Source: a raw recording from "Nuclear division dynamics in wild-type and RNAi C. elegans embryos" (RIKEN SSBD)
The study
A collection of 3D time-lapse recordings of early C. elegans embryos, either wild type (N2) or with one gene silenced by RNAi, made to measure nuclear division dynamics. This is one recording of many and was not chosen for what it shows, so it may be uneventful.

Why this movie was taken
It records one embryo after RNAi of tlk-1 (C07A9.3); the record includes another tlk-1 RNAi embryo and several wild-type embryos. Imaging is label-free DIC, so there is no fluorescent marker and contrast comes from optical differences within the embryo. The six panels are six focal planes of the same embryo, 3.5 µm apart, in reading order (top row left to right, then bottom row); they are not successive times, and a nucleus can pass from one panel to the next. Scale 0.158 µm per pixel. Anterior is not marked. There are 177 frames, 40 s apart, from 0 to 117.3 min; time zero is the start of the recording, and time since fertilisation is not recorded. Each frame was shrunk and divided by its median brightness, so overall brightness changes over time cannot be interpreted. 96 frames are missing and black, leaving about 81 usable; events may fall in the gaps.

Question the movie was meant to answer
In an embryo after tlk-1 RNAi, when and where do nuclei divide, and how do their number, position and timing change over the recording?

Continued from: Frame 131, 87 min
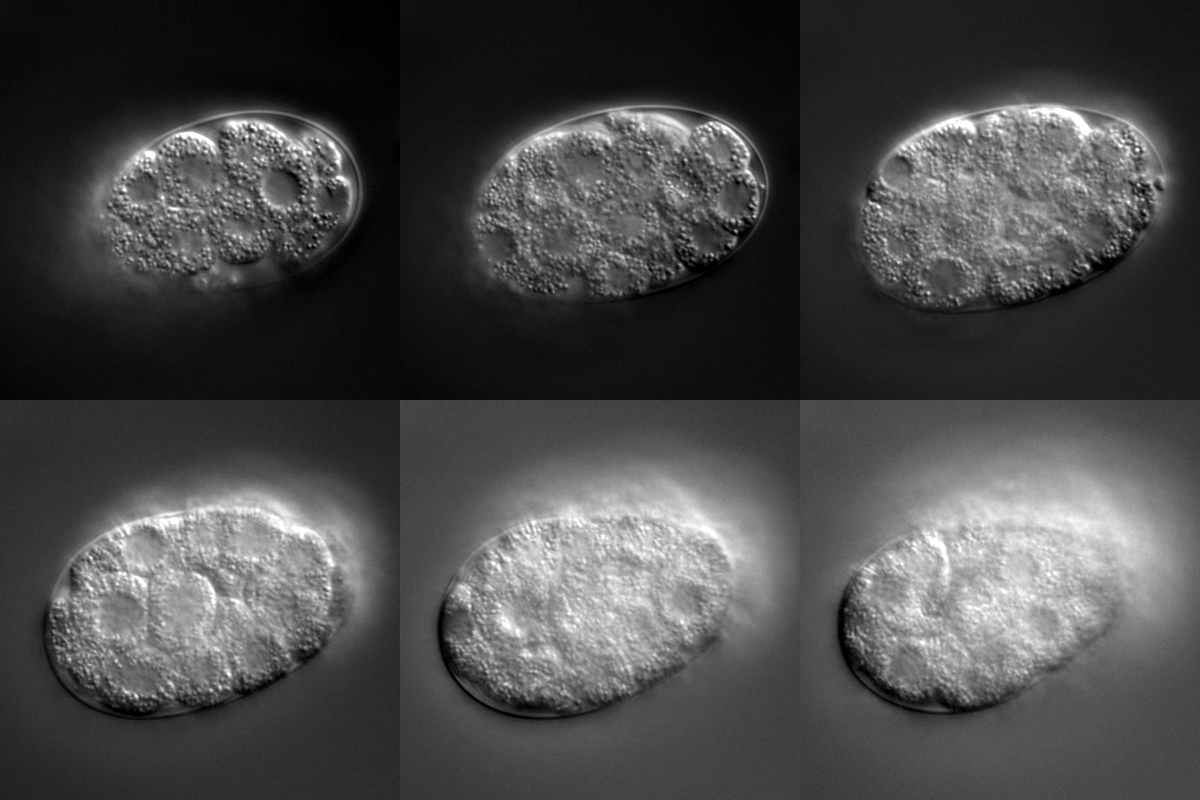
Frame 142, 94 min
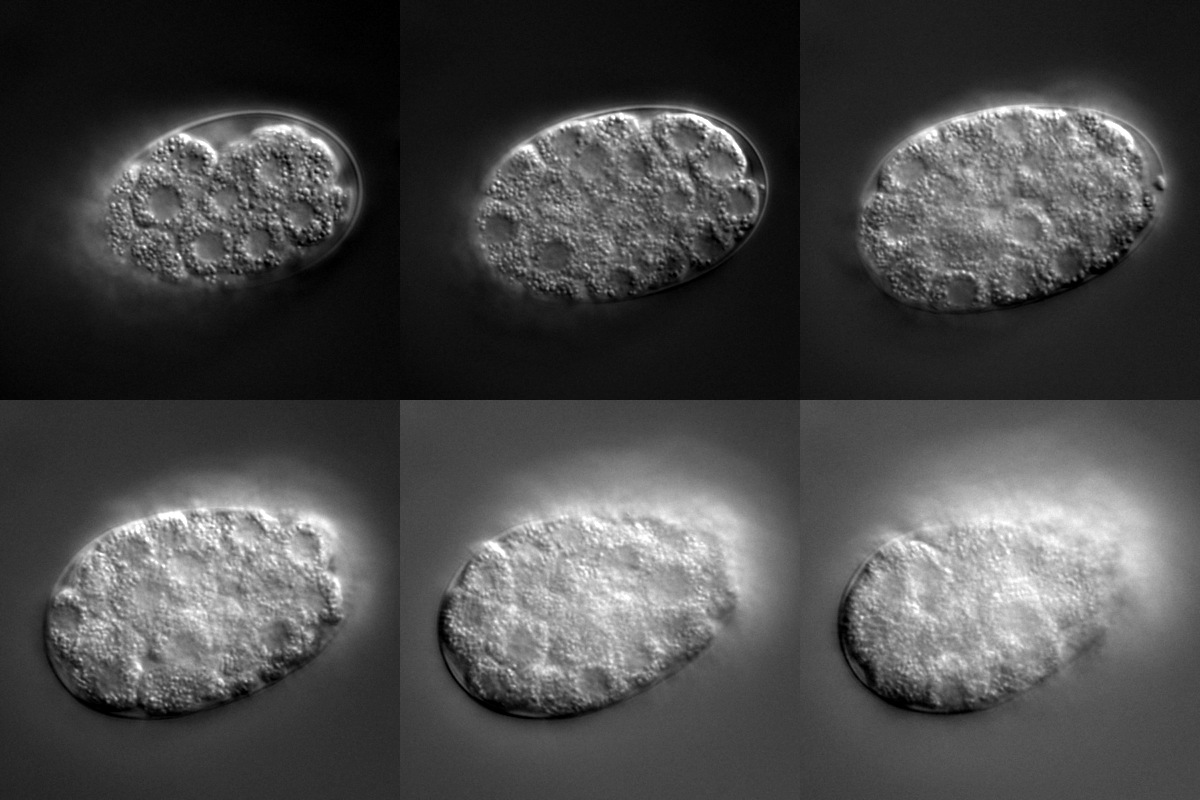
The AB lineage has probably completed most of its fifth division round, which would take it from sixteen cells toward thirty-two and the embryo to roughly 44–50, an estimate rather than a count. Between 87 and 89 min the anterior upper cells round into lobes and new clefts cut the surface. One anterior cell still holds a large nucleus at 88 min, at least a minute after its neighbour's had broken down, so division is no longer strictly synchronous. By 90 min smaller, more numerous round nuclei already occupy the upper planes, and they are crisper at 93–94 min, as daughters return to interphase. Nuclear size is falling with cell size, as expected when cleavage occurs without growth.

The two internalised E daughters also enter mitosis. The anterior one loses its nuclear border by 87 min and becomes a broad clear zone stretched across the embryo's axis at 88 min; the posterior one's nucleus narrows and softens by 89 min, and neither parent nucleus remains at 90 min. They therefore probably divide inside the embryo, after ingression, as in wild type, and nearly in step with each other. The deepest cleft becomes shallower, compatible with ventral closure or simple relaxation.

After tlk-1 RNAi, nuclei still re-form without obvious fragmentation or arrest.

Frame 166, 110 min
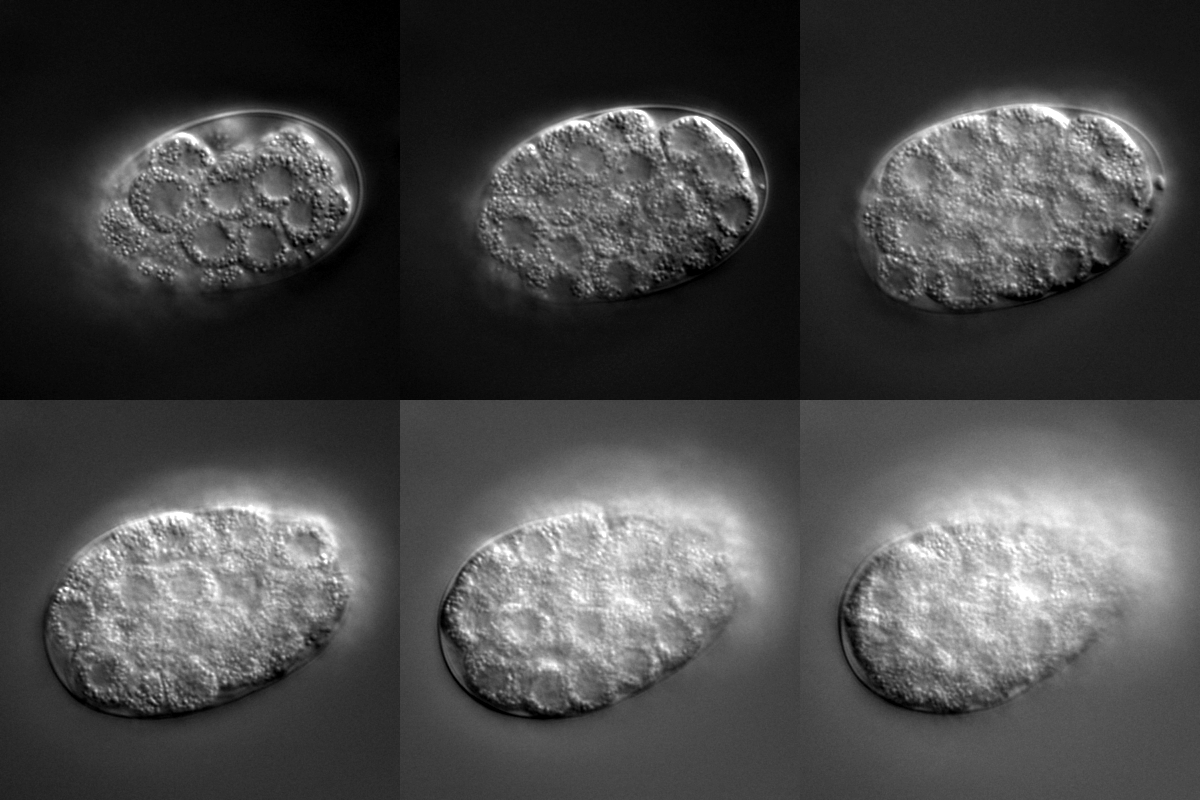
The AB lineage stays in a long interphase, and its nuclei grow toward the next mitosis. The upper nuclei stay round and bounded throughout, look distinctly larger by 110 min, and none clearly breaks down. The anterior and upper clefts, shallow by 105 min, deepen again by 107–110 min, probably as cortical tension rises and the cells round up. About 20 minutes have passed since daughter nuclei re-formed, and a wild-type embryo recorded in the same way has an equally long interphase at this stage, so this is not evidence of a tlk-1 delay.

Deeper cells follow their own schedule. Near the embryo's centre, two or three round nuclei stand close together by 99–103 min where the two E daughters had divided, so these are probably internalised E granddaughters, though I cannot trace every one. A large, sharply outlined round cell in the deeper planes at 99–100 min has lost that outline by 103 min; it may be an MS descendant that divided, but movement out of focus is possible. Posterior cells with intact nuclei pull away from the shell, opening a gap, perhaps as they round up before mitosis. Nuclei show no obvious fragmentation.

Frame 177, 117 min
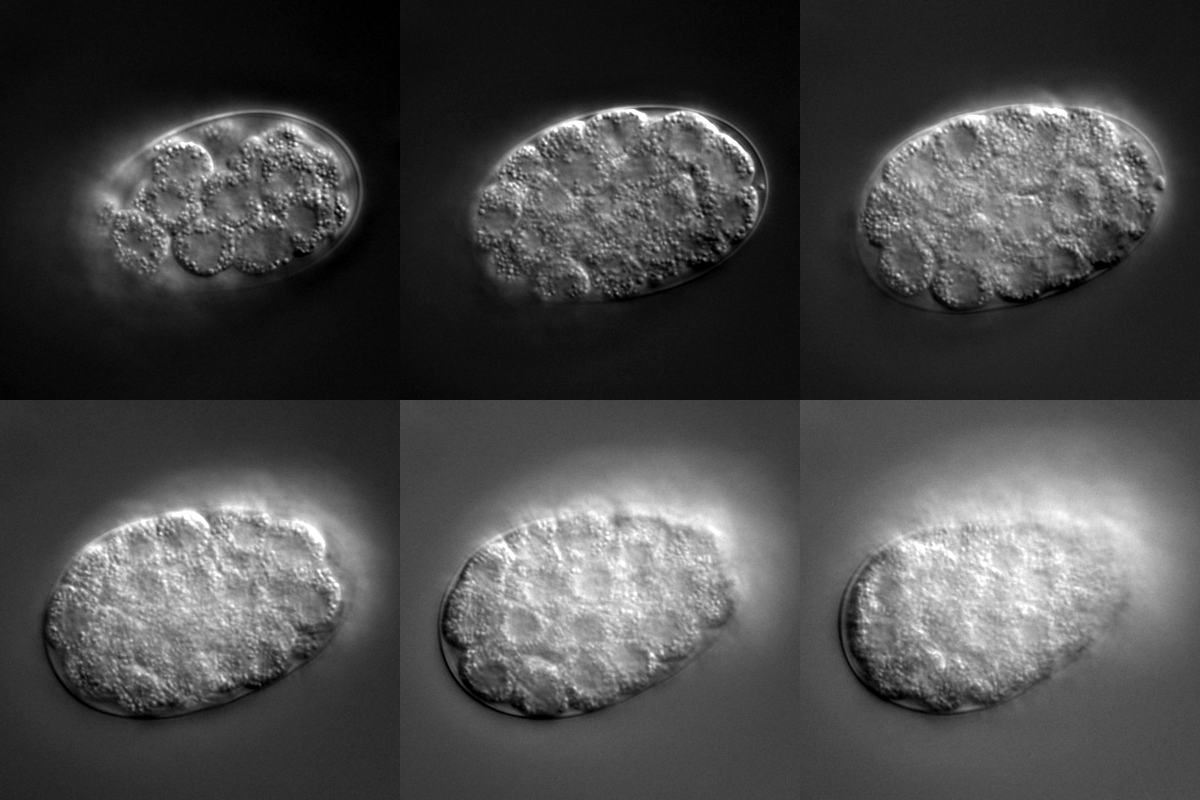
The AB lineage is entering its next division round, which in wild type would take it from 32 cells toward 64. Upper nuclei that were round and sharply bounded at 110 min are broader or irregular at 115 min. By 117 min, several cells are nearly spherical, with a soft-edged clear area filling the middle and yolk granules confined to a thin rim. That suggests late prophase or envelope breakdown, while rising cortical tension opens the gaps between cells. One anterior cell keeps a more distinct nucleus, so synchrony remains loose. No furrow is clearly complete when recording stops. The previous onset was near 86 min, so this cycle lasts about 29 minutes, little longer than the one before and close to about 27 in a wild-type embryo recorded in the same way.

Posterior cells also round up at several depths. The central nuclei in the fourth plane fade by 112 min while others remain one plane deeper; sinking or mitosis of internalised E descendants are both possible.

Across the recording, tlk-1 RNAi causes no visible arrest or nuclear fragmentation. Knockdown strength is unknown, and subtle missegregation remains untested.

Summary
The embryo cleaves without growing, so cells and nuclei become smaller while polarity and contact signals give each lineage its own clock. P0, probably in mitosis at 0 min, had divided by 4 min into a larger AB and a smaller P1. AB and P1 had divided by 19 min. AB-lineage cells then divided in near-synchronous waves at about 28–30, 43–48, 59–62 and 86–90 min. Another wave was beginning at 115–117 min. EMS followed its AB neighbours at 31–36 min, then P2 probably divided at 34–39 min. E, MS and C divided at about 49–56 min and P3 probably at 58–60 min. The MS daughters divided at 70–73 min and the C daughters probably at 77–82 min. Two putative E daughters moved inward by one plane at 79–82 min, compatible with gastrulation though apical constriction was not seen, then entered mitosis inside the embryo at 87–89 min. Nuclei disappeared as envelopes probably broke down, then re-formed round in the daughters. Cells rounded and separated around mitosis, then flattened together, probably through changing cortical tension and adhesion.

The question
The movie answers it partly. Nuclear number rose from one mitotic cell (0 min) to four at 19 min, about six to seven at 30–34 min, about twelve at 49 min and roughly 23–24 at 66 min. I estimate 44–50 at 94 min. Most AB nuclei I could follow lay in the upper planes, although one ABp branch lay in the deepest; E, MS and P-lineage nuclei lay deeper or posterior. The intervals between AB mitoses lengthened from about 15 to 28–29 min. A wild-type embryo from the same collection gave about 15, 16, 26 and 27 min by the same reading. Frames at 30, 49 and 66 min show this best. After 66 min, gaps and overlapping cells prevent full tracking. No arrest, failed cytokinesis or nuclear fragmentation is evident, but with one detailed wild-type timing and unknown knockdown, a small tlk-1 effect cannot be excluded.

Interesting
1. The AB cycle lengthened abruptly: about 15 min between the 28, 43 and 58 min onsets, then about 28 and 29 min. The wild-type embryo makes almost the same jump, so it is most likely normal slowing. The remaining 1–2 min per late cycle is within scoring error, temperature or embryo variation, and only weakly suggests a replication-checkpoint delay from poor chromatin assembly. Compare more temperature-matched wild types with histone- and PCNA-labelled tlk-1 embryos, with and without checkpoint depletion.

2. Every cytokinesis I could follow succeeded, including two close anterior AB cells whose border, unclear at 66 min, was visible at 68–72 and 82 min. Other work reports that TLK-1 is needed for chromosome segregation and cytokinesis, and that its RNAi kills embryos (PMC6361200). Weak knockdown or persisting maternal protein may explain the difference, or death may come later through TLK-1's role in transcription; the movie cannot tell these apart. TLK-1 staining and hatching counts for the same embryos, with a histone marker for bridges, would decide.

3. A small posterior cell has an unusually sharp, ringed border at 66 min and then moves one plane deeper. It is probably P3 or P4, but could be D. The border may reflect rounding or different cortical tension; identity is moderately uncertain. PGL-1 P-granule labelling with lineage tracing would identify it, and laser ablation of its cortex would test tension.

